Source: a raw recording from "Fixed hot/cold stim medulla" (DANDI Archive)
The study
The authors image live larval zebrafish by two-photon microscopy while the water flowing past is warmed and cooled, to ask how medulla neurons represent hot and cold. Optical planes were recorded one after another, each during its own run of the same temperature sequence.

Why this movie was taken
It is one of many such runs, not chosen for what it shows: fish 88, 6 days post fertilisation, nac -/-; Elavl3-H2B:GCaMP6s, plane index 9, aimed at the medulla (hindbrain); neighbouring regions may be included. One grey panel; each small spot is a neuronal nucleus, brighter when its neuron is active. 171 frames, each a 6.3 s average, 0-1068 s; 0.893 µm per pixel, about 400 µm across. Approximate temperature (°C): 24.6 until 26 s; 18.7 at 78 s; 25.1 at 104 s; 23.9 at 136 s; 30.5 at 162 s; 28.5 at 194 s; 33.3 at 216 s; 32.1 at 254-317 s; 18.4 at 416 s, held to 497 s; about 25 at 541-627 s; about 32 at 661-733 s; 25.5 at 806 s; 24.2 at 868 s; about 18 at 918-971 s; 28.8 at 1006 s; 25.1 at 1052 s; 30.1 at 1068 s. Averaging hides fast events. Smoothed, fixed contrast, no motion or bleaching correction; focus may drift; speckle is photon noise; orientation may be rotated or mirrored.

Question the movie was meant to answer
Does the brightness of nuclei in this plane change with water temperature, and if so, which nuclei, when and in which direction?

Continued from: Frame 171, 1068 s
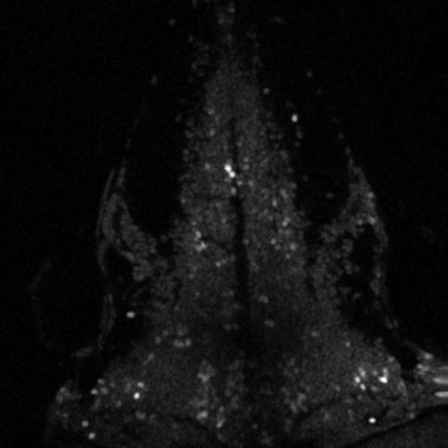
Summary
Hindbrain neurons in this fish respond mainly to cooling, with a large adapting component and a smaller sustained one. Neurons in the lateral clusters, flanking groups and slit-side pairs brighten as water cools (44-75 s, 339-415 s, 773-792 s, 886-924 s), even starting near 29 °C, and fade when cooling pauses (817-861 s), so they partly signal falling temperature. In the 18 °C holds the response decays at different speeds: flanking groups and the weaker lateral cluster fastest, slit-side pairs and the stronger lateral cluster more slowly (about 40% left after 55 s in the first hold, 70-80% after 37 s in the second). What remains is lost around rewarming. Steady heat leaves most neurons quiet (239 s). Brief medullary bursts at 214, 653 and 1005 s accompany warming, but similar ones at 553 and 729 s occur in steady water and the final warming triggers none, so swimming or arousal probably contributes. Cold-sensitive input probably drives the cooling response, but this movie cannot trace it, and H2B:GCaMP6s smears firing over seconds.

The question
Largely answered for cooling, only in part for warming. Many lateral, flanking and slit-side nuclei brighten with cooling, repeatedly and on both sides. The best comparison is 848 s (24.6 °C) with 955 s (about 18 °C), roughly similar sections in which every one of these groups is about 1.6-2.4 times brighter in the cold; 0 s and 924 s lie at different depths and should not be compared. By 490 s, late in the first hold, the excess over a matched neutral section at 867 s is only 20-40%. Other planes of this fish and one other fish also peak at the end of each deep cooling and decline in the hold; a third fish responds more weakly, with large fluctuations in neutral water.

Few nuclei brighten with warming. A pair by the stronger side's outer strand lights in most warmings (101-119, 157-170, 515-559, 647-666, 987-1018 s), weakly at 214-226 s, and not by 1068 s. One isolated nucleus outside the narrow medulla is bright through both 32 °C plateaus and dark at 18 °C, but also flashes during rewarming and is dark near 29 °C at 1018 s. Its neighbour, about 24 µm away, does the reverse, lighting in each of the four main coolings. Depth shifts follow temperature, so registered traces over repeated runs are needed.

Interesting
1. Slit-side neurons lag the lateral clusters by about one or two frames (6-13 s) in the deep coolings, but persist no better than the stronger lateral cluster. The hindbrain may hold a spread of adaptation speeds and thresholds rather than a relay from change to level. Moderately sure of the timing, unsure of the wiring. Cooling steps at several speeds and holds, with faster volumetric imaging, would test this.

2. Discrete nuclei along the outer strands and in the flanking groups are bright in cold, and one strand pair brightens with warming. Some strand cells, which I first took for skin, may therefore be peripheral neurons, perhaps in cranial ganglia, with opposite temperature preferences. Low to moderate confidence, because focus changes here. Ganglion markers and ablation would test it.

3. The medulla's bursts at 214 and 653 s recruit largely the same neurons, nearly separate from the cold-responsive ones. This could be a heat-evoked population or a motor ensemble that heat makes more likely to fire. Recording tail movements during the same stimulus would separate these.

